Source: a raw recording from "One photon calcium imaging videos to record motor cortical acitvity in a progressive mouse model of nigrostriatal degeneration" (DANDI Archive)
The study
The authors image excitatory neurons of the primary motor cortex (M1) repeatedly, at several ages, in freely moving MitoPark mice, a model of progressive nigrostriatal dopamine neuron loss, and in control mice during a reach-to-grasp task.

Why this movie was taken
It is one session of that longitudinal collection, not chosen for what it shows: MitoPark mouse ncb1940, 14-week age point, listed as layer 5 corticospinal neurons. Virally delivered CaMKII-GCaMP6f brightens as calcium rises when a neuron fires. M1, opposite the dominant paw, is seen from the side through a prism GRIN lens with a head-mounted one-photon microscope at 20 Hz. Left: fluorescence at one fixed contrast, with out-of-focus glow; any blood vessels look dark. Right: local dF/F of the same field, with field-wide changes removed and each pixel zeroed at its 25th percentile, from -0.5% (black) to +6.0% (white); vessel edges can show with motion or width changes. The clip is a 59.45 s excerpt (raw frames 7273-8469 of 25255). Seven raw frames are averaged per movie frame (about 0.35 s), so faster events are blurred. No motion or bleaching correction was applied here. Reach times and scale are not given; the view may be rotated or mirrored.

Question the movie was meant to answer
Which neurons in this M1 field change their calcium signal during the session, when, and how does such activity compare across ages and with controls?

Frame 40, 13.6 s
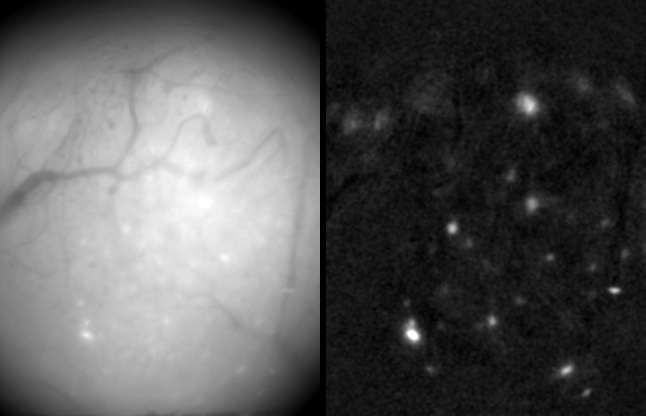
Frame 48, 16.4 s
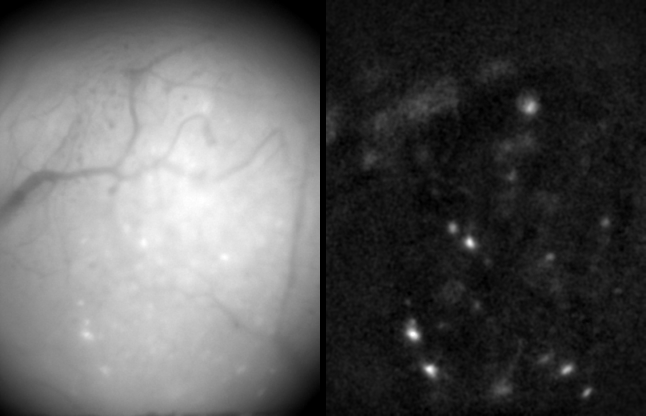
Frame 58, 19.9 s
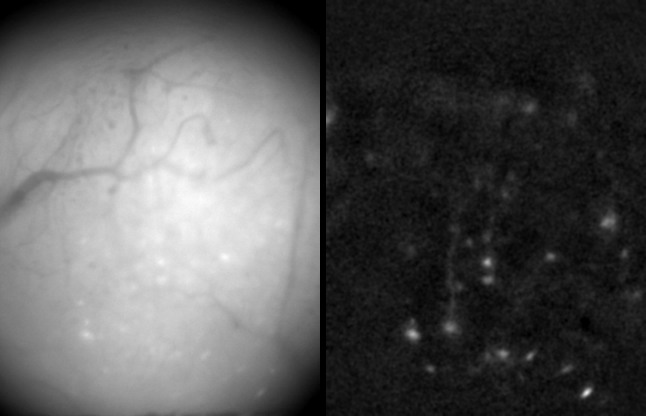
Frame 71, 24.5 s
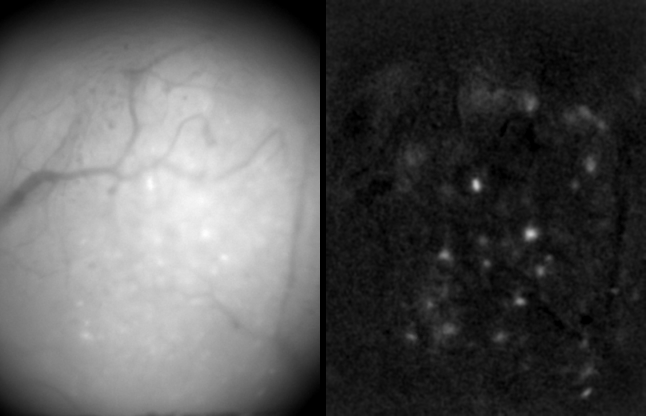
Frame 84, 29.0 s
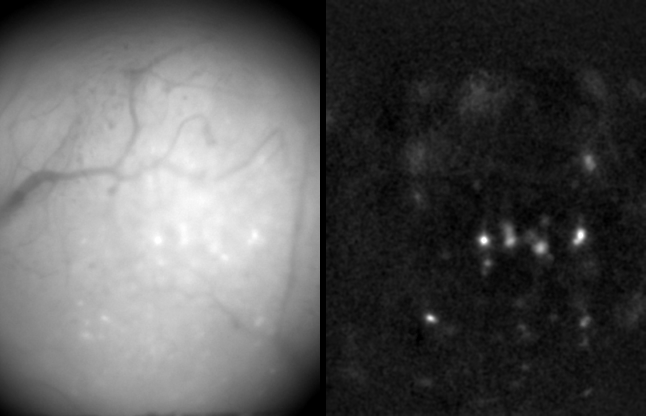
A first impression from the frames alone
A thin, flat source fires repeatedly, has a collinear companion, and is not easily explained by lens distortion. The source brightens at about 13, 31-32, 36-37, 40.6-42, 47.6 and 57 s, with a fast rise, slower fall and a visible raw-fluorescence change, so calcium entry is likely. The notes put its shape down to off-axis distortion. At 57.4-57.7 s, however, a soma almost touching it looks compact, and the deepest sources near the field edge are stretched along the rim while this one is stretched across it. At 38.8-39.2 and 47.6-47.9 s a smaller spot appears beside it on the same line. It may be a neurite running across the apical axis, a clipped or vessel-masked soma, or a cell seen at a prism edge. Firing in this recurrent, stereotyped way is unusual here, as most sources are compact and more variable.

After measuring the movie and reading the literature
Flat calcium source lies across a blood vessel
In one mouse's motor cortex, one small flat source lying across a blood vessel flashed eight times in a minute and was stretched the opposite way to nearly all its neighbours; it is most likely an ordinary neuron, and why it looks flat could not be tested.

Cell identity and the cause of the flattening cannot be tested in these files; what follows is one source in one mouse.

In this prism view of motor cortex a small flat source at the right flashes 8 times in 59 s, 7 times strongly, each strong one raising the raw image by 16-27 grey levels. Its fitted shape is nearly constant, about 9 by 5 pixels. It does not follow frame motion.

The first reader was right that simple lens distortion does not explain the shape. Of 22 elongated rim sources, 20 are stretched along the rim and 2 across it, this one included; the result holds for three centres and three thresholds. Two cells almost touching it are stretched the other way. One farther neighbour is weakly horizontal (AR 1.21), and other animals have a few radial fits too, so the case is uncommon, not unique. Simulated round or rim-stretched sources put through similar filtering at that site keep their shape, and a vessel shadow of the measured depth does not flatten them.

Two points of the first reading need correction. The source is not beside the vessel but centred on it, its long axis matching the vessel's width and nearly perpendicular to it; it is the only one of 108 sources so placed. And the companion is a separate source: 2 events against 8, with a correlation barely above chance.

Four weeks later in the same mouse a flat horizontal source lies 3 px from the registered position, closer than 96% of random points. But 4 of 5 neighbours had no match within 5 px in that minute, and it fired 3 times, so lasting identity is likely but unproven.

Its rise and fall match 102 other sources, so a neuron is the best guess. GRIN astigmatism has two focal planes (PMC10838304); a neuron at another depth could be turned, but no focus series exists. A vessel-wall cell would lie across a vessel and fire at a similar rate (PMC8294852). Against it, the promoter is neuronal, no signal runs in step along the vessel and vessel darkness did not change, although that test misses changes of about 5%.

It ranks first or joint first in event count under nine rules, usually by one or two events, in one minute; this may be chance. The passages of the source preprint I read (PMC13252005) do not mention it. A real, unusually placed source, most likely a neuron, of modest interest.

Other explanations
1. Neurite or horizontal process (about 12%). For: long axis across the apical axis; lens explanation is weak. Against: only about 9 px long; no continuation in the regression map; companion shares at most 2 of 8 events' times.
2. Vessel-wall (mural) cell (about 8%). For: only 1 of 108 sources on this vessel, spans it, near-perpendicular; 8 events/min is like awake smooth muscle (9.4 +/- 3.0/min, 3.1 +/- 1.3 s; PMC8294852). Against: CaMKII promoter; smooth-muscle signals there are synchronous, whereas no positive correlation beyond the shift null was found along the vessel except at the source and within about 6 px; FWHM 1.7 s; 3 events at 18 weeks; no darkness change tied to events. That last test missed an injected 5% change and found 10%, and could not be made at the source itself. The negative correlations just above and below (about -0.3) fit the filter's surround, but local vessel darkening is not excluded.
3. Two sources merged (about 5%). Against: constant shape.
4. Motion, vessel-width or processing artefact (about 3%). Against: raw rise, no shift correlation, simulation.
The rest is unassigned.

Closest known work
Nearest: PMC10838304 (opened), GRIN astigmatism growing towards the field edge with separate tangential and sagittal planes; same optics class, but two-photon and no single source turned against neighbours. PMC12048154 (opened), long GRIN lenses with strong astigmatism, dim blurred edge cells and mixed signals of adjacent cells; two-photon. PMC8294852 (opened), mural cell calcium; geometry and rate resemble this source, but driver line, method and synchrony differ. PMC13252005 (source preprint, opened), cells as traces. Left as new: only one example of a vessel-crossing, counter-oriented source in one-photon prism data; no report of that was found in my searches, which were limited.

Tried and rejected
Companion as part of the same process: not supported (2 events against 8). Frame motion: rejected. Vessel darkness after events, above and below: nothing beyond null, sensitivity only about 10%. Synchrony along the vessel: none positive. Filter, averaging and vessel shadow as cause of the flat shape: simulated round and tangential sources kept their shape, on real quiet frames; the seven-frame averaging was covered because real averaged frames were used, while motion during a bright event was not simulated. Apical dendrite above the source: not supported. Baseline gap in the vessel at the source: not supported. Raw-trace exponential decays were unstable and dropped.
Averaging, resizing and excerpting: 400x520 to 320x416 is the same 0.8 factor in both axes, so it cannot flatten a source; seven-frame averaging blurs timing, so order within 0.35 s is unknown; the minute-long excerpt could have made the event rank and regularity by chance.

